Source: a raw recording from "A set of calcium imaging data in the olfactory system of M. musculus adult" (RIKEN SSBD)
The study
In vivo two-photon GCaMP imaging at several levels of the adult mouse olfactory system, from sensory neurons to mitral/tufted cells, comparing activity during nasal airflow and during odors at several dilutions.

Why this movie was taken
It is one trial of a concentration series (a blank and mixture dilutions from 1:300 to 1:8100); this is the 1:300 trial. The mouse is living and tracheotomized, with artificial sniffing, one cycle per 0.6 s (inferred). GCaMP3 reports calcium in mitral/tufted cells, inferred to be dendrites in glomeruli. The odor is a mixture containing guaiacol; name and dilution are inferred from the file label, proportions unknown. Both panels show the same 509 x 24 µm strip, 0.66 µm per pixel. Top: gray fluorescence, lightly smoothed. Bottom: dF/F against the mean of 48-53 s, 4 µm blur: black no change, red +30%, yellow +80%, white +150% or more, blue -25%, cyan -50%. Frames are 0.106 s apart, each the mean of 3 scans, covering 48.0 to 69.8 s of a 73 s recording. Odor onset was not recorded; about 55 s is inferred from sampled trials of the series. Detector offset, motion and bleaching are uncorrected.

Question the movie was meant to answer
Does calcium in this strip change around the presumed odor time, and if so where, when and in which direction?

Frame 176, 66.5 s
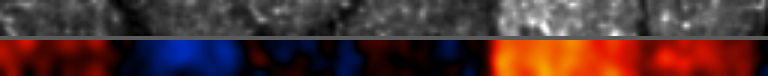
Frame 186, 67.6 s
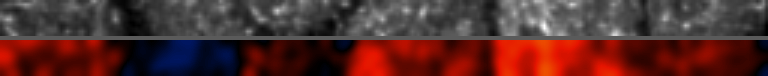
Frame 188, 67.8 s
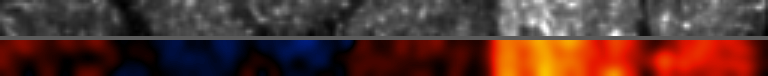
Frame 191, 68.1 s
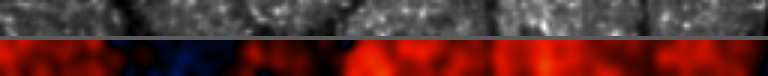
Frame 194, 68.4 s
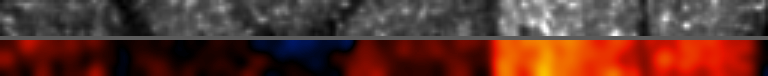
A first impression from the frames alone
After long suppression, glomerulus 4's airflow crests grow sniff by sniff to several times their pre-odor size. The notes give successive crests of about 5, 13, 18, 29, 34 and 41% above the mean, against about 10% before odor, and growth has not levelled off at 69.4 s. Troughs rise only from about 9% low to 8% high, so most of the gain is in the volley within each sniff. Simple recovery from adaptation should return to the old crest and stop. Exceeding it suggests either regained sensitivity to falling residual odor (exit from depolarization block) or post-suppression potentiation, from more glutamate release or less inhibition. Suppression is reported as no weaker at 1:8100, which fits poorly with block by high concentration alone.

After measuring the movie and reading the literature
Silenced olfactory glomerulus overshoots its airflow rhythm after odor
In one mouse, after an odor silenced one smell-processing unit for about ten seconds, its response to each artificial breath came back and grew to about 1.5 to 2.3 times its pre-odor size in all four odor trials and not at that time in the no-odor trial; whether this is a rebound or a reaction to leftover odor is untested.

The tests that would separate the causes (odor-clearance curve, sensory-terminal imaging, shuffled dose order) cannot be run here, and one test I could run went against my first reading; what follows is a firm observation with an undecided cause.

Before odor, glomerulus 4 (G4) brightens with every artificial sniff by about 14% peak to trough. At about 55 s it fires one large burst, then loses its rhythm and stays below baseline for some ten seconds. The rhythm then returns and outgrows its old size. At 1:300 the crests run 5, 13, 18, 28, 34, 41%, as the reader wrote, and the separately rendered gray panel shows the same climb. The volley reaches about 2.3 times its pre-odor size; "several times" fits only the crest, because the trough rose as well and supplies nearly half of the gain. The gain is uniform across G4.

All four odor trials do this, ending at 1.5-2.3 times base; the blank ends at 0.94. Sparse sampling and noise cannot fake it, nor can motion, saturation or repeated frames. This is one glomerulus, one mouse, one trial per dilution, and the clip ends before a plateau.

Why does it overshoot? The late rhythm keeps almost its pre-odor timing, within 15 degrees, while the odor-excited G3 stays shifted by 80-98 degrees. That first suggested a rebound of the ordinary airflow rhythm. But in the blank, where G4 brightens at the presumed odor time, possibly from contamination, its rhythm also grows, to about twice its size, and stays nearly in phase. The late odor-trial state resembles that blank event, so traces of odor acting on a sensitive glomerulus explain it as well. At matched mean, only two of four odor trials exceed the blank's scatter. G6 overshoots after hardly any suppression, so silence is not required. Against lingering odor, the 1:300 trial recovers about 1.2 s before the weaker ones, though dose and probable order are confounded. I put lingering odor at 45%, rebound at 40%, indicator nonlinearity alone at 10% and drift at 5%. These weights are inference.

Rebound after odor inhibition is known: four of seven odor-inhibited juxtaglomerular neurons fired above their prestimulus rate after offset (PMC3578271). What is left as new is the sniff-by-sniff growth of an airflow-locked glomerular rhythm at nearly preserved phase, repeated over four dilutions. The source paper could not be read; its Figure 6 or S6 may plot these traces.

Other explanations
(a) Post-suppression rebound or raised gain on the ordinary airflow rhythm, about 40%. For: 4 of 4 odor trials and not the blank's late period; late phase minus pre-odor phase is +3, +15, +11, +12 deg against +7 in the blank, while G3 stays shifted by 80-98 deg; suppressed floor and last absolute amplitude are nearly equal across dilutions (gray 0.113-0.129; 0.0545-0.0577). Against: phase cannot exclude trace odor, because the blank's event is also nearly in phase. With the mean within 2% of base, odor trials give 1.33, 1.26, 1.50, 1.19x, but blank windows from 59 s on span 0.79-1.28x, so only 2 of 4 exceed the blank's scatter. G6 overshoots too (3.67, 2.33, 1.59, 1.31x) after a mean drop of only 1-5%, so deep silence is not required.
(b) Indicator nonlinearity on a raised mean, about 10% as sole cause. For: amplitude follows the mean in odor trials and blank alike. Against: it does not explain why the mean overshoots.
(c) Drift of focus, laser or airflow, about 5%. Against: late blank G4 flat (0.94x); G2 at 0.79-1.02x in three odor trials; G3 and G5 blank flat. For: G1 rises to 1.85x in the blank, so G1 is not used as support; G2 at 1:8100 has an abnormally weak pre-odor rhythm.
(d) Simple return to the old level: excluded within the clip, 4 of 4 exceed their pre-odor maximum.

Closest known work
Nearest, opened: PMC3578271. Odor-inhibited juxtaglomerular neurons in mouse bulb resume firing at offset, 4 of 7 rebounding above prestimulus rate; it also reports inhibited glomeruli and OFF cells. Same: overshoot after odor suppression. Differs, and what is left as new: a mitral/tufted glomerulus silenced after an onset burst, sniff-by-sniff growth of its airflow-locked rhythm, near-preserved phase, and repetition over four dilutions.
PMC8474650 (opened): of 500 mitral/tufted glomerular measurements, 28 on and off, 2 off, 9 suppressed. Same compartment; no airflow rhythm in the passages read.
PMC11908152 (opened): sensitive mitral/tufted glomeruli often fall at higher concentration through inhibition; bears on the suppression, not the overshoot.
PMC6597857 (opened): artificial inhalation imaging; no rebound in the retrieved passages.
PMC5719977 (opened): background adaptation; no overshoot in the retrieved passages.
PMC4219419 (opened): no match for offset or rebound.
PMC4585128 (abstract only): habituation after 30 s odor, the opposite direction, different test.

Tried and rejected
Tests needed that cannot be run here: odor-clearance curve, sensory-terminal imaging, clean-air flush, repeats with shuffled dose order, anything after 69.8 s (no plateau seen).
Run and against my first reading: the amplitude-versus-mean comparison with the blank. I withdraw a matched-mean excess as evidence for rebound, and lower that explanation.
Could processing have made it? Averaging 3 scans per frame and about 5.65 samples per sniff cannot (simulation). Blur, color map and baseline division scale percentages but apply alike before and after; the gray panel agrees. The excerpt can mislead about the end: the ramp may level off or fall later. Offset alters percentages; it cannot turn a flat amplitude into a growing one.
Rejected: motion (at most 0.51 px sideways), duplicate frames and saturation, bleaching (wrong direction), growth localized to the G3-facing side, larger absolute effect at 1:300. A check returned nothing; the phase table in a check used a wrong period and was redone at 0.598 s. The search in a check was refused (limit), so the literature check is incomplete.

